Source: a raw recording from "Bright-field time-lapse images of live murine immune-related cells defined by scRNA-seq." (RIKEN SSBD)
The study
The depositors filmed single live mouse cells in bright field, then isolated each with an automated cell picker and profiled it by single-cell RNA sequencing, which gave its type. One set covers three cell lines (T cell, leukemia, hematopoietic progenitor); the other covers primary CD4+ T, CD8+ T and B cells from blood.

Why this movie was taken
It is one recording of many in a collection pairing live-cell images with sequencing-defined cell types, and was not chosen for any event. It shows one cell typed as leukemia line, apparently imaged in a mixture of the three lines (inferred from the file name). Single panel, greyscale transmitted light, one focal plane, Nikon Ti2-E, 20x objective. There is no reporter; brightness is optical contrast and depends on focus. 30 frames, 1 min apart, 0 to 29 min. The field is 32 x 32 µm, enlarged 4x to 0.08 µm per pixel, with fixed contrast. The crop appears re-centred on the cell in each frame (inferred), so travel across the dish cannot be read. Any other cell in view is of unknown type. No treatment or control is recorded; medium, temperature and substrate are unknown.

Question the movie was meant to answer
No specific question is recorded; neutrally, what do the cell's shape, outline and internal texture look like over 29 min, and do they change?

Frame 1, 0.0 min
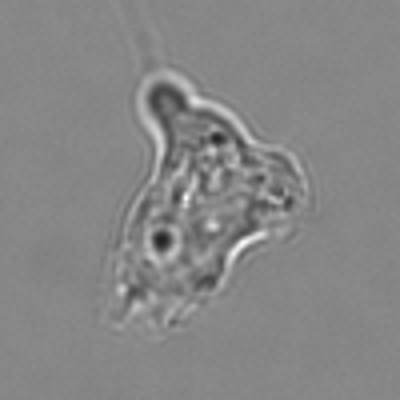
This is a single living mouse cell, later typed by its transcriptome as belonging to a leukemia line. Such a cell sets its shape by balancing actin polymerisation, which pushes the membrane outward, against myosin contraction of the cortex and adhesion to the dish. With no reporter, contrast comes from refractive index and focus, so outline and texture over 29 min are the only readouts, to be paired with the expression profile.

The cell is spread and polarised, not the rounded form typical of many suspension leukemia lines, so it is evidently gripping the substrate. It tapers to a thick, strongly refractile knob, from which a faint thin strand runs on across the dish, probably a retraction fibre marking the rear. The opposite end is broad, thin and frayed into ruffle-like folds, probably the leading lamella, and a second lobe bulges from one flank. The concave edges between these extensions suggest a cortex under tension between adhesion sites. One frame cannot establish the direction of travel.

The cytoplasm is rich in granules and vesicles. The large dark body with a pale ring could be a vacuole, lipid droplet or ingested particle; the nucleus is not clearly delimited. The continuous outline and organised extensions suggest a live, active cell.

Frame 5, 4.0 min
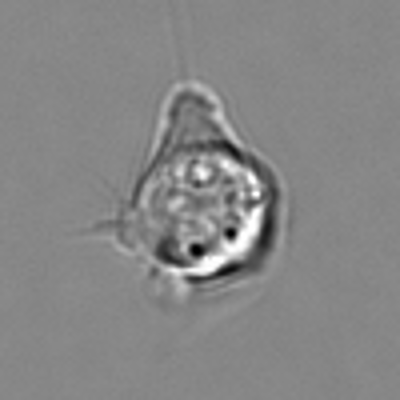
The cell crawls away from its strand, rebuilding its leading side within minutes while the knob trails. Against the faint fixed texture of the background, the body shifts about 3 µm sideways in the first minute, then advances roughly 10-13 µm in each of the next three. Migrating dendritic cells reach 5-20 µm/min (PMC8184920), so the pace suits a leukocyte crawling actively, though one cell cannot exclude drift. The knob is therefore a working rear, and the strand is probably a retraction fibre drawn out behind it.

The ruffled leading end stays active to about 2 min. By 3 min the cell has a steep-edged lobe on one flank and a narrow process ahead. By 4 min the lobe is withdrawn, but the body sits where the process reached, so cytoplasm probably flowed into that protrusion while myosin contraction pulled in the other. The body is now compact, with a strongly refractile margin on one side; focus adds to the contrast. Fine spikes on the opposite flank could be retraction fibres or new filopodia.

The knob widens into a smooth cone nearly free of granules, probably filled with actin-rich cytoplasm. Dark bodies and a ringed vesicle are carried around inside, too fast to track individually with confidence.

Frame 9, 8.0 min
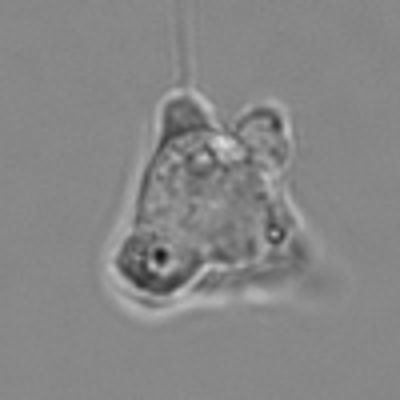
The cell pauses while compact, then spreads and crawls on, building new protrusions on the side facing away from the knob. It moves only about 2 µm between 4 and 5 min, when it is nearly spherical with a small ruffle opposite the knob, then 9-12 µm in each of the next three minutes. The ruffle points the way: by 6 min the body, now elongated and folded, covers the ground it reached. By 7 min a thin sheet spans two pointed corners, probably adhesion sites with membrane stretched between them. By 8 min one corner has filled into a thick lobe, a thin veil runs along the far edge, and a rounded lobe has appeared beside the knob within a minute. That lobe could be a pressure-driven bleb or an actin-filled pseudopod.

The strong marginal contrast has faded as the footprint grows, consistent with a flatter cell, though focus contributes. The knob and strand persist throughout, so the rear is carried along behind the cell while its front is rebuilt.

The small round inclusions appear dark-centred or bright-centred, as refractile droplets do at different heights, so my earlier "dark bodies" and "ringed vesicle" may be one class, perhaps lipid droplets.

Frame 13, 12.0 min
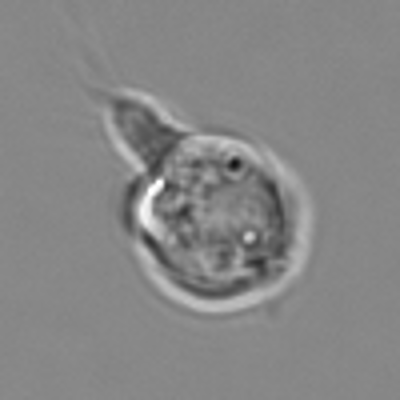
The cell advances, stalls for two minutes while protrusions come and go, then moves on as a rounded body ahead of a narrow stalk. Between 8 and 9 min it travels about 8 µm toward the veiled corner of the far edge, abandoning the thick lobe and the rounded lobe beside the knob; ruffles now crowd the flank on the abandoned side. From 9 to 11 min it moves only about 1 µm per minute. In that pause it elongates at 10 min, with a broad rounded lobe opposite the knob and a pointed corner on its flank, then draws both in by 11 min. Probably actomyosin tension outcompetes protrusions that fail to hold the substrate. At 11 min folds and spikes edge the side away from the stalk, and by 12 min the body has advanced about 9 µm over that ground and mostly smoothed them away. The bright crescent beside the stalk may be a membrane fold, strengthened by focus.

The granule-free knob persists but changes length, and its strand swings round to lie behind the new heading, as expected of a trailing rear. Granules stop at the stalk's base, perhaps excluded by a dense cortical network.

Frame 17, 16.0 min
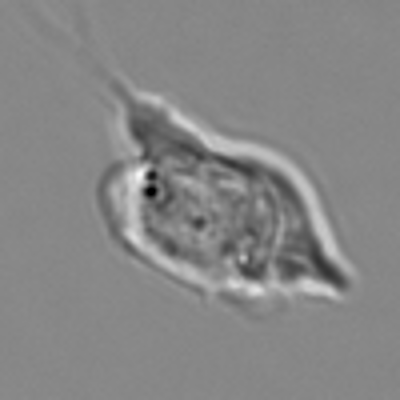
The cell leaves its rounded state and gradually picks up speed, ending stretched between its trailing knob and a tip pointing ahead. It moves only about 1 µm by 13 min, when a broad lobe carrying granules and a dark inclusion swells beside the knob, leaving a cleft at its base. Cytoplasm probably flowed in under cortical pressure, though local actin growth could also push it out. It then advances about 4, 8 and 6 µm in successive minutes, away from the strand. At 14 min folded sheets edge the far side and fine fibres line the opposite flank. A pointed corner is clear by 15 min, and its tip lies about 7 µm further on by 16 min, so it is extending rather than holding one spot; the smooth concave edges still suggest tension between it and the knob.

Granule-free cytoplasm fills the sheet at 15 min, and both the lobe beside the knob and the new tip at 16 min, so the knob is not unique in excluding granules. The bright crescent now follows the granule boundary, making a thickness step or cortical barrier more likely than a simple membrane fold. The knob shrinks to a bead, then broadens again, and by 16 min its strand appears forked.

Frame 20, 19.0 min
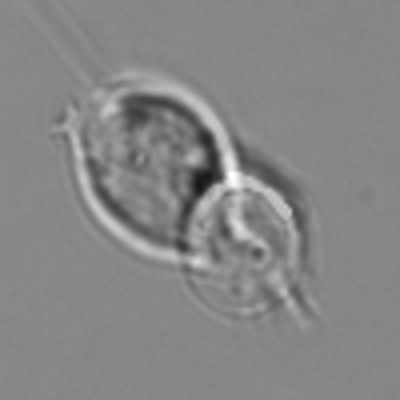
The cell loses its forward tip and slips back, then surges ahead, rounds and abruptly changes its outline. By 17 min the pointed tip is gone and the body lies 4-5 µm nearer the strand, so the tip had no lasting grip. A granule-filled lobe narrowing to a fine point has replaced it. Over the next minute the body advances about 12 µm, and by 18 min the lobe is lost in a rounded body with a thick far margin, consistent with renewed cortical contraction.

At 19 min, after only 2-3 µm of travel, a round, pale compartment about 9 µm across overlaps the leading end, with few inclusions and a thin, smooth rim. It may be a large bleb, cytosol pushed out where membrane let go of the cortex. The body's edge remains visible through it, and a thin cell edge runs alongside to a short straight process beyond it, so a second cell drifting over or under this one is a real alternative. No such disc lay there a minute earlier, which argues against a resting neighbour. If it stays joined and shrinks back, a bleb is favoured.

The knob has merged into the rounded body while the strand remains, so the tether outlasts the visible knob.

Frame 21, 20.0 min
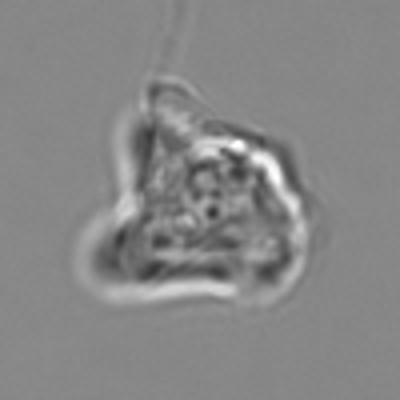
The cell loses its rounded shape and the pale compartment within a minute, swinging about 13 µm sideways as it respreads into a three-cornered body. Its strand swings through roughly 50° with it, and the old and new lines meet about 10 µm from the cell. The cell therefore seems to have pivoted on a taut tether, probably after its leading end let go, though drift may have helped.

No circular outline remains, and a resting neighbour should still lie partly in view. That fits a bleb whose membrane regained an actin cortex and was pulled back by myosin. In other cells blebs expand in about 10-30 s and retract over 1-2 min (PMC4632591), so growth and loss of one this large within two minutes is just possible. Its withdrawal was not caught, and a loose cell drifting away is still possible.

One corner tapers back toward the strand, so a granule-poor cone has re-formed there. Two blunt lobes extend away from it, and the concave edges around them suggest renewed cortical tension. Along one flank a thin, clear margin lies outside the bright, granule-limiting crescent, again consistent with a thickness step or dense cortex holding organelles back. Dark and ringed inclusions crowd the centre.

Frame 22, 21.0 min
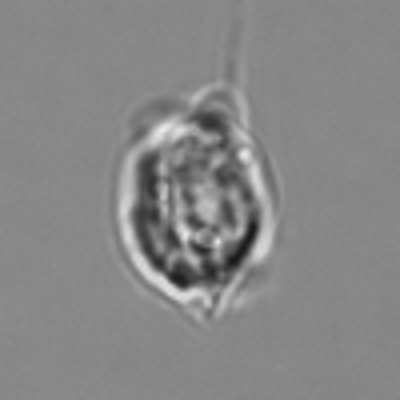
The cell contracts while moving, withdrawing one blunt lobe and drawing its body into the ground held by the other, so that a three-cornered shape becomes a compact oval about 12 µm wide. The body travels about 7 µm toward that second lobe, so one of two competing protrusions probably became the path while the other lost its grip. Concave edges between lobes have become convex, as expected if cortical myosin tension rounded the cell. A stronger, nearly continuous refractile margin fits a thicker body, though focus also affects it.

At the end opposite the strand, thin edges converge on a notched point beside a faint sheet. These are probably folds of membrane left over as the surface area shrank, or a small remaining adhesion. At the strand's base, the cone has shortened to a low, granule-poor cap, and a faint rounded veil beside it could be a small bleb or a ruffle. The strand persists, so this tether has again outlasted the cell's protrusions. Inclusions are packed more densely, probably because the same contents now occupy a smaller footprint.

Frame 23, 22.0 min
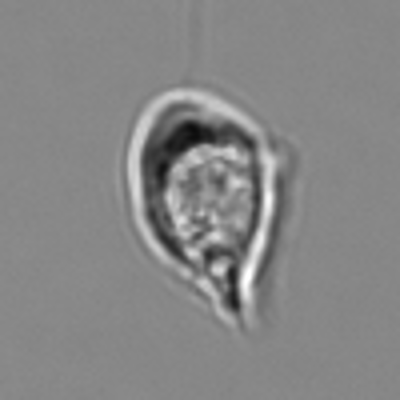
The cell redistributes its contents within a minute, turning a compact oval into a teardrop while its overall length, about 19 µm, barely changes and its body shifts about 4 µm sideways. The strand-bearing end becomes a broad, smooth dome as the granule-poor cap and neighbouring veil disappear, probably because cortical tension or internal pressure rounded it out. The opposite end, notched a minute ago, narrows into a tapered tail holding a bright inclusion. Its tip lies about 6 µm from where the notch was, so the point moved with the cell rather than staying stuck while the body pulled away.

The contents separate too: a grainy mass about 7 by 8 µm lies inside a clearer rim, widest under the dome. It could be the nucleus, or organelles packed together behind a dense cortex; a focus shift may have sharpened its edge. A clear cap opposite a narrow tail resembles amoeboid polarity in other leukocytes. Yet this cell has mostly travelled with the strand behind it, so the dome is more likely a rounded rear and the tail a forward process. The strand is fainter but still reaches toward the dome, perhaps thinner or out of focus.

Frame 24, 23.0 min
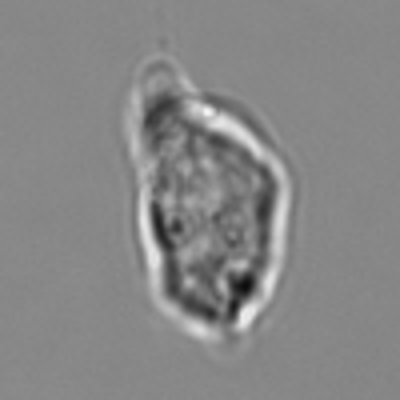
The cell advances about 11 µm away from the strand within a minute, and its body now covers the ground its tapered tail reached. That tail was therefore a leading process, filled by cytoplasm flowing forward, not a trailing attachment, and its place is taken by a blunt end. Only a faint rounded veil remains beyond it, perhaps a thin ruffle or small bleb.

At the strand end, now clearly the rear, the dome is replaced by a smooth, pale lobe about 4 µm wide beside a thick, bright shoulder. Its clear, rounded tip fits a bleb, though it could be the knob re-forming as the body moves on.

Granules now fill most of the body, and the wide clear rim is largely gone. The compact grainy mass is therefore less likely to have been the nucleus alone than packed organelles that have since spread out, though a focus change could also hide its edge. The strand is barely detectable above the new lobe, so whether it is still attached is unclear.

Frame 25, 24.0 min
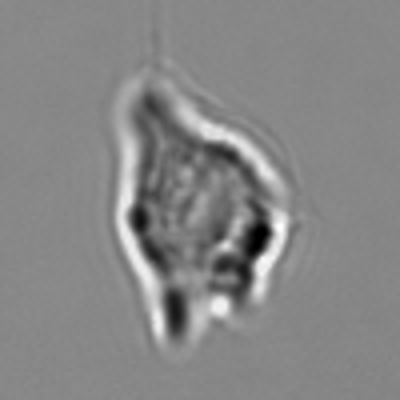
The cell advances about another 10 µm away from the strand, re-forming the cone at its rear and breaking up its blunt front into separate protrusions, so both poles are remodelled on the move. The smooth pale lobe is gone. A bleb pulled back by a rebuilt cortex would fit, though the lobe may simply have been absorbed into the new cone. The strand is distinct again and meets the cone's tip, so its fading at 23 min was more likely a focus effect than detachment. The straightened flanks running from that tip suggest tension as the body pulls ahead.

At the leading end, a granule-free finger about 4 µm wide extends along one side, probably an actin-filled pseudopod. Beside it, the margin opens into curved folds around dark pockets and a bright bead. These could be ruffles folding over, perhaps trapping fluid, or vacuoles and droplets pressed together.

A grainy mass about 7 by 9 µm is again distinguishable centrally, keeping the nucleus a possibility alongside packed organelles.

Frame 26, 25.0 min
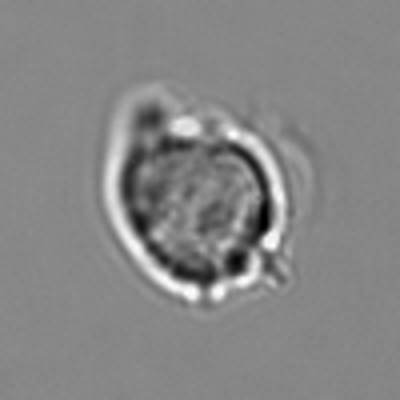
The cell rounds up as it advances about 8 µm, its body covering the ground where the finger and open folds stood a minute ago. Cytoplasm therefore probably flowed into the leading protrusions rather than all of them being pulled back, while cortical myosin tension made the flank smooth and convex. The new leading side carries a notched, beaded margin and a short straight process about 2-3 µm long, perhaps gathered membrane and a fine spike. A faint curved veil along the neighbouring flank could be a thin ruffle or shallow bleb, though diffraction fringes lie close by.

At the rear, the cone shortens to a blunt, granule-poor cap. The strand itself cannot be made out with confidence; having faded and reappeared before, it may be out of focus rather than released.

Grainy cytoplasm now fills most of the rounded body, about 11 µm across, instead of forming a distinct central mass. That again favours shifting organelles over a nucleus alone, although rounding and focus could obscure a nuclear edge.

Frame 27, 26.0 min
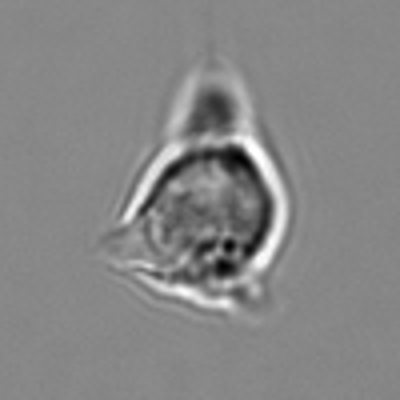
The cell spreads out of its compact oval and turns, shifting about 5 µm sideways toward a thin sheet it has pushed out, while the cone at its rear is rebuilt. The blunt cap has become a granule-poor cone about 6 µm long, and the strand again leaves its tip, so its disappearance at 25 min was probably loss of focus rather than release. Straight flanks fit cortical tension pulling against that tether and a new far corner.

That corner is a flat, nearly granule-free sheet, probably an actin-driven lamella gripping the dish, with folds along its edge. A small ruffled flap lies at the other far corner; the short process and the flank veil have gone. The cell thus has two candidate fronts on the side facing away from the strand.

Inside, a grainy body about 9 µm across shows a smooth curved edge facing the sheet, while dark round inclusions cluster at its far side. Such an edge revives the nucleus as a candidate, though a thickness step where the body meets the sheet could produce the same line.

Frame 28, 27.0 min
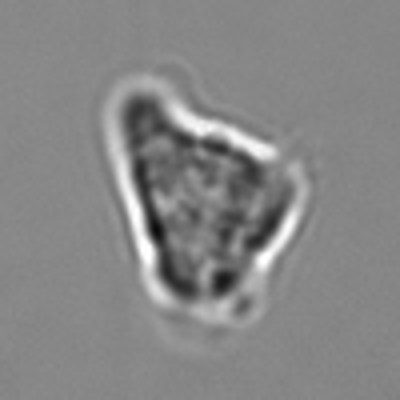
The cell chooses between its two corners within a minute: it withdraws the thin sheet and advances about 7 µm over the side where the ruffled flap lay, becoming a blunt wedge about 19 µm long. The sheet's grip was therefore brief, and its loss probably let contraction pull the body onto the other heading. In place of the tapered, granule-poor cone there is now a rounded lobe at the rear, offset to one side and partly filled with grainy cytoplasm. The bright boundary across the cone's base has gone, so whatever held granules back there was temporary, perhaps a cortical network that disassembled or a step that vanished as the region thickened. The strand cannot be made out, but earlier reappearances make release uncertain.

A new corner has formed on the flank, where the refractile margin thins and breaks, probably a flat protrusion. The straight edges on either side suggest tension between it and the lobes. At the leading end, a small rounded bulge carries a dark spot and a faint veil extends beyond, perhaps a thin ruffle or bleb.

Mottled cytoplasm now fills the body, and the curved internal edge is lost, weakening the case that it was the nucleus, though focus could hide it.

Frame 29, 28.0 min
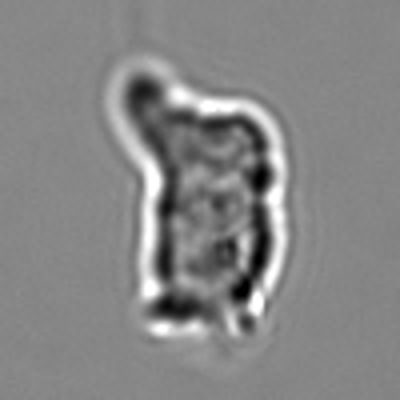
The cell makes its longest single-minute advance so far, about 14 µm away from the strand, as it lengthens into a column about 22 µm long. The body now begins roughly where the wedge's leading end was, so it has travelled nearly its own length. The flank corner is left behind and withdrawn, and its thin, broken margin is replaced by a continuous, refractile flank with a rounded shoulder. That fits an ungripped protrusion pulled in by cortical myosin while cytoplasm streams toward the front.

The rounded lobe at the rear narrows into a bent, granule-poor knob. A faint streak lies beyond it, so the strand has probably persisted, out of focus, rather than released. Granules seem to have left a region they had only partly entered, again favouring reversible exclusion, though the cell is less sharply focused here.

At the leading end, the margin folds into a blunt flap beside a small, dark-centred process, probably ruffles, while a faint veil again lies beyond. Grainy cytoplasm sits inside a darker rim, but now as an elongated mass. That fits organelles reshaped with the body, although a deformed nucleus could lie among them.

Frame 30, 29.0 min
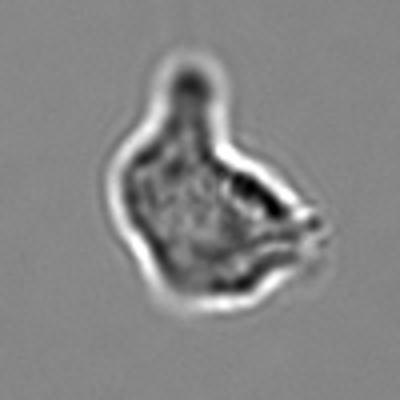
The cell's front collapses within a minute and its body slips back about 6 µm toward the strand, bending from a column into a compact form about 12 µm wide with two arms roughly at right angles. The old leading folds lay well beyond the cell's present edge, so they were probably withdrawn as their grip failed, and the beaded tip now on the flank is more likely a new protrusion than the old one swung round. Ridges converging on that tip suggest membrane gathered towards a small contact, or ruffles folding over.

The strand-end knob straightens into a neck about 3-4 µm wide, its outer part still granule-poor. A faint streak beyond it suggests the strand persists. Mottled cytoplasm reaches the neck's base, and no nucleus is delimited.

Over 29 min, the cell remade its front almost every minute, yet it kept the strand end at its rear and, against the fixed background, ended about 140 µm away after a path of roughly 210 µm. Pauses, turns and two slips back toward the strand interrupted the advance. This fits a weakly adherent, contractile cell crawling by amoeboid migration, although drift cannot be separated without neighbours.

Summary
A cell of this kind is expected to move by balancing actin-driven protrusion, cortical myosin contraction and adhesion, none of which is labelled here. Although the crop follows the cell, the faint fixed texture of the background slides past it and lets travel be read. This leukemia-line cell ended about 140 µm from its start after a path of roughly 210 µm, averaging about 7 µm/min, within the 5-20 µm/min of migrating dendritic cells (PMC8184920). It mostly moved away from a granule-poor knob and thin strand, which therefore mark the rear. It ran at 9-13 µm/min (1-4, 5-9 min), stalled (9-11, 12-13 min), slipped back (16-17, 28-29 min), swung 13 µm sideways (19-20 min) and ran again (22-25, 27-28 min). The front was rebuilt almost every minute: some protrusions were withdrawn, while others were overtaken as the body advanced into them (3-4, 22-25 min). A pale, bleb-like compartment about 9 µm across appeared at 19 min and was gone at 20.

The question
The movie answers the descriptive question clearly for outline and partly for internal texture. The outline changes at nearly every one-minute step, between spread (0, 8, 20 min), compact (5, 9, 21 min) and elongated forms (16, 22, 28 min), yet polarity lasts: the strand end trails throughout. Internally, grainy cytoplasm with dark or ringed inclusions is often bounded by clearer regions, most sharply at 16 and 22 min. The refractile margin is stronger in many later frames, but thickness and focus cannot be separated. No nucleus is securely identified, and fast inclusions cannot be tracked. Travel assumes the stage returned to the same place each minute; drift in the medium cannot be excluded, though pauses, turns and alignment with polarity favour crawling. Forces and adhesion are not measured. Three other cells of this line ranged from nearly stationary and round (median 0.5 µm/min) to similarly mobile (mean 6 µm/min), so this vigour is not universal.

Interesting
1. The rear is the stable feature, while the front is remade. The strand lies behind the cell as it turns, and at 19-20 min the cell appears to pivot on it, so it is probably a retraction fibre acting as a tether. Another cell of this line carried a granule-poor knob at its trailing end without a visible strand, so the knob probably does not need one. I am confident of the polarity, less so of the tether's role. Interference-reflection movies with laser cutting of the strand would test it.

2. Granules are reversibly excluded from the knob, cone and some protrusions (16, 26 min), and partly re-enter the rear lobe at 27 min. In migrating dendritic cells lysosomes gather in the rear uropod (PMC8184920), so a granule-poor rear is notable. A dense cortical actin network could be a filter, although thinness and focus could mimic one. Confidence is moderate. LifeAct, organelle and nuclear labels in z-stacks, with mild actin disruption, would distinguish them.

3. The large pale compartment at 19 min may be a giant bleb. Nothing lay at its spot a minute before or after, which argues against a resting neighbour. Blebs elsewhere expand in 10-30 s and retract over 1-2 min (PMC4632591), so its timing is just possible. Confidence is low, because a drifting cell remains possible. Membrane and actin reporters at 1-2 s intervals in the full field would show whether it is continuous with the body, and blebbistatin would test myosin dependence.

